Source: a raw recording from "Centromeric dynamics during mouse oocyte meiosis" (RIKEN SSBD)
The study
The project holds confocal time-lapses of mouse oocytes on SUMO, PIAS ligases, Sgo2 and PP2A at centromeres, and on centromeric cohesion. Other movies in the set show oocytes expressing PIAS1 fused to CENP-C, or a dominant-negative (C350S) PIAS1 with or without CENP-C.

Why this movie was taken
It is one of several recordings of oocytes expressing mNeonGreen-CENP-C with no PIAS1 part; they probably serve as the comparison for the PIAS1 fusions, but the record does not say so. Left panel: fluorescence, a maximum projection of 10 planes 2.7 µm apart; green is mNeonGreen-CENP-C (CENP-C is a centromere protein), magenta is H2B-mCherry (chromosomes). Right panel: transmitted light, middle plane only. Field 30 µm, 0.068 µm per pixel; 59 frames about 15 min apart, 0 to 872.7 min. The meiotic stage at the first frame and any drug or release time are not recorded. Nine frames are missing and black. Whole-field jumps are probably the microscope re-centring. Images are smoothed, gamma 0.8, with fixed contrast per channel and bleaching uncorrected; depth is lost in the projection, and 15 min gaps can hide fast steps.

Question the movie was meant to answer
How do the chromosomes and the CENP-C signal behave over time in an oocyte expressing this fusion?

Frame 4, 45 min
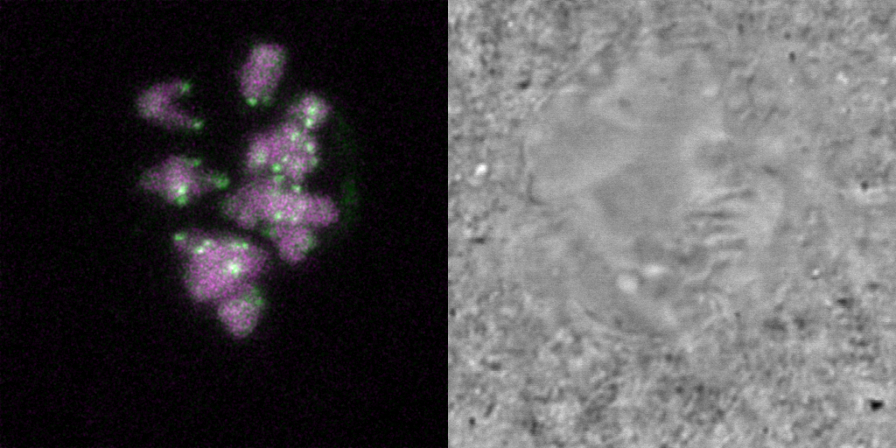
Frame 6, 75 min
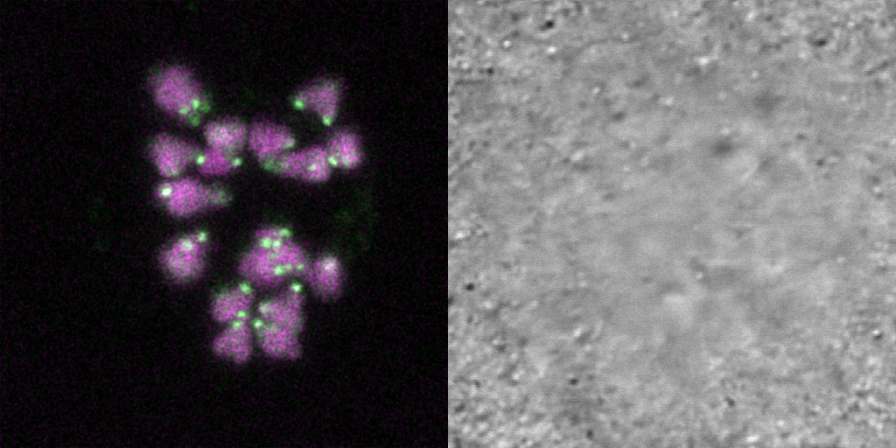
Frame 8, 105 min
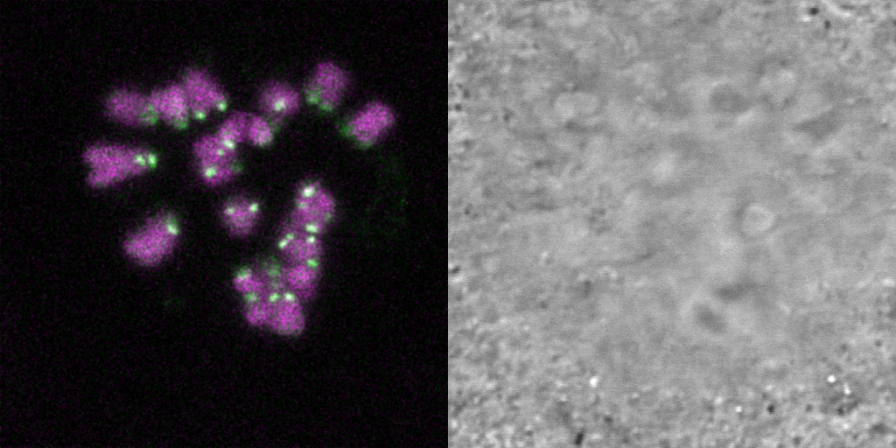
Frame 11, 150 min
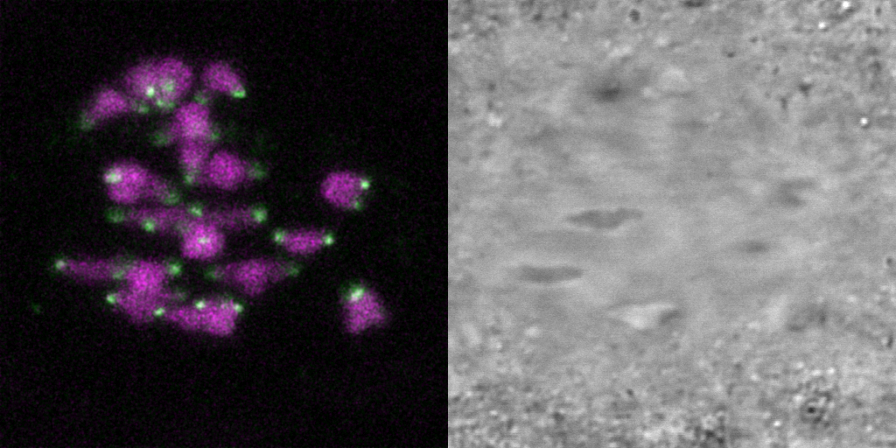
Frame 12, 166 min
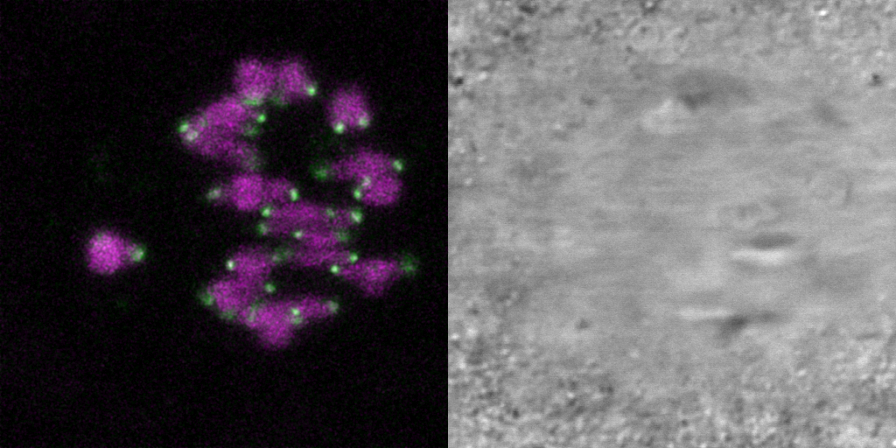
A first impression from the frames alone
The CENP-C fusion marks a chromosome-free structure that goes from ribbon to fragments to two pole-associated patches and partial rings. Seen: an H2B-poor CENP-C ribbon borders the chromatin at 30-60 min and breaks into faint spots on both flanks by 120-135 min. It gathers into patches on both sides by 196-241 min and becomes bars, arcs and partial rings about 5 µm across at 617-692 min. The patches turn with the bivalents. Known: mouse MTOCs stretch, fragment and sort to two poles in a similar sequence. Inference: excess CENP-C probably binds acentriolar MTOCs or a spindle-pole domain, which is not where a centromere protein is expected. It could also be a self-assembled or envelope-derived body swept poleward.

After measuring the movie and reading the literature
Tagged centromere protein also appears at spindle ends
In one mouse egg given a fluorescent version of the centromere protein CENP-C, a faint second pool away from the chromosomes spread to both sides and ended as caps and partial rings at the ends of the spindle; a second egg clearly and a third faintly showed a pair like it, while a fourth did not.

What would settle this is missing: no MTOC or tubulin label, no mNeonGreen-only oocyte, no dose series and no endogenous stain. The structure is seen; its identity is inferred.

Tagged CENP-C in this oocyte marks centromeres and, early on, chromosome arms. A second pool, about a tenth as bright as the brightest on-chromatin green, lies off the chromosomes with almost no H2B. It begins as a ribbon beside the chromatin, appears as scattered spots on both flanks, and becomes patches on opposite sides, then bars, arcs and partial rings at both ends. A plain area count does not prove it, because red halo, uneven background and even the patternless L1 movie pass the same threshold.

Position carries the case. From 196 min the line through the patches follows the bivalents to a median 4.3° in 37 frames while both turn, though glow from kinetochores may help that agreement. In six frames at about 480-560 min the lower patch lies where visible spindle fibres end. As projected pole distance falls and the plate looks more oblique, the patch goes from a bar to an open ring (Spearman -0.84, 16 consecutive frames of one pole). Tilt therefore contributes, but a flat ring cannot give the late aspects of 1.2-1.6, so real spreading, a non-flat form or contamination remains. Projection and coarse planes may also cut rings into bars.

An opposite pair is clear in 2 of 4 CENP-C oocytes and faint in a third, all from one session. The fourth, with many lost frames, shows no convincing pair; PIAS1-CENP-C from the positive session shows no persistent pair; the PIAS1(dn) oocyte shows none but is an insensitive control.

The best explanation is that some fusion protein sits on acentriolar MTOC or pole material, about 75%. EGFP-Cep192 follows the same course of ribbons, fragments and two poles (PMC4501430). Aggregates or pole membrane are the main rivals. Whether excess protein is needed is open: my comparison of arm staining did not match times, and PIAS1-CENP-C, with strong arm staining, argues against a simple dose effect.

The record is silent and the article was unavailable. The nearest paper opened shows CENP-V at MTOCs in mouse oocytes (PMC8586017); MIS12, a CENP-C partner, has been placed at oocyte poles, but this was not confirmed (PMC13336412). What is left as new is CENP-C itself, in three oocytes at most, without a marker. Practically, CENP-C spots at oocyte poles should not automatically be counted as kinetochores.

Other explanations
1. Self-assembled CENP-C aggregate carried poleward: about 9%. For: PIAS1-CENP-C has a compact body at frames 8-9. Against: paired ribbons and arcs at both ends, recurrence in L14.
2. Pole-domain (LISD-like) or membrane/envelope material at the poles: about 9%. For: arcs and rings could be membranous; no marker excludes it. Against: thin rim at fibre ends rather than a filled pole.
3. mNeonGreen itself, autofluorescence or bleed-through: about 4%. Against: H2B-poor; none in PIAS1(dn), an insensitive control from another session.
4. Unrecorded green MTOC marker or other session-specific cause: about 3%. For: all positives share the 5 January session. Against: not recorded, and PIAS1-CENP-C of that session lacks the pair.
Within the MTOC reading, a pool at natural CENP-C level versus one caused by excess cannot be separated.

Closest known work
Nearest opened: PMC8586017 (passages), CENP-V-GFP in mouse oocytes lies on chromosomes and at gamma-tubulin-positive MTOCs at GVBD, then on spindle and poles. Same: a tagged centromere-named protein at MTOCs. Differs: CENP-V binds microtubules and coats the spindle; it is a different protein. Left as new: CENP-C, with a pole cap or rim and no visible spindle coating, but without an MTOC marker.
PMC4501430 (passages opened): EGFP-Cep192 MTOCs, ribbons, fragments, two poles. Same course; different, centrosomal marker.
PMC13336412 (passages opened): cites MIS12 at mouse oocyte poles; itself finds kinetochores and no confirmed pole signal. A CENP-C partner, not CENP-C.
PMC5101189 (not opened; abstract): MIS12 complex binds CENP-C.
PMC10987117 (not opened; abstract): RNF20 at centromeres and spindle poles of mouse oocytes.
No report of CENP-C at MTOCs or poles in mammalian oocytes was found in the searches that ran; the last two did not run.

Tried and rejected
Area count as proof: unspecific. Looser shape mask: opposite sign, contaminated by kinetochores and noise. 'Bars to rings is mainly perspective', in my first draft: narrowed, since aspects of 1.2-1.6 exceed what a flat tilted ring allows. Arm-green comparison as evidence for excess: withdrawn, times not matched and PIAS1-CENP-C disagrees. The 0 min streak as a stretched MTOC: may be a chromatin thread. Clumps before breakdown in L14/L18: L18's have H2B counterparts. PIAS1(dn) as a clean negative: insensitive.

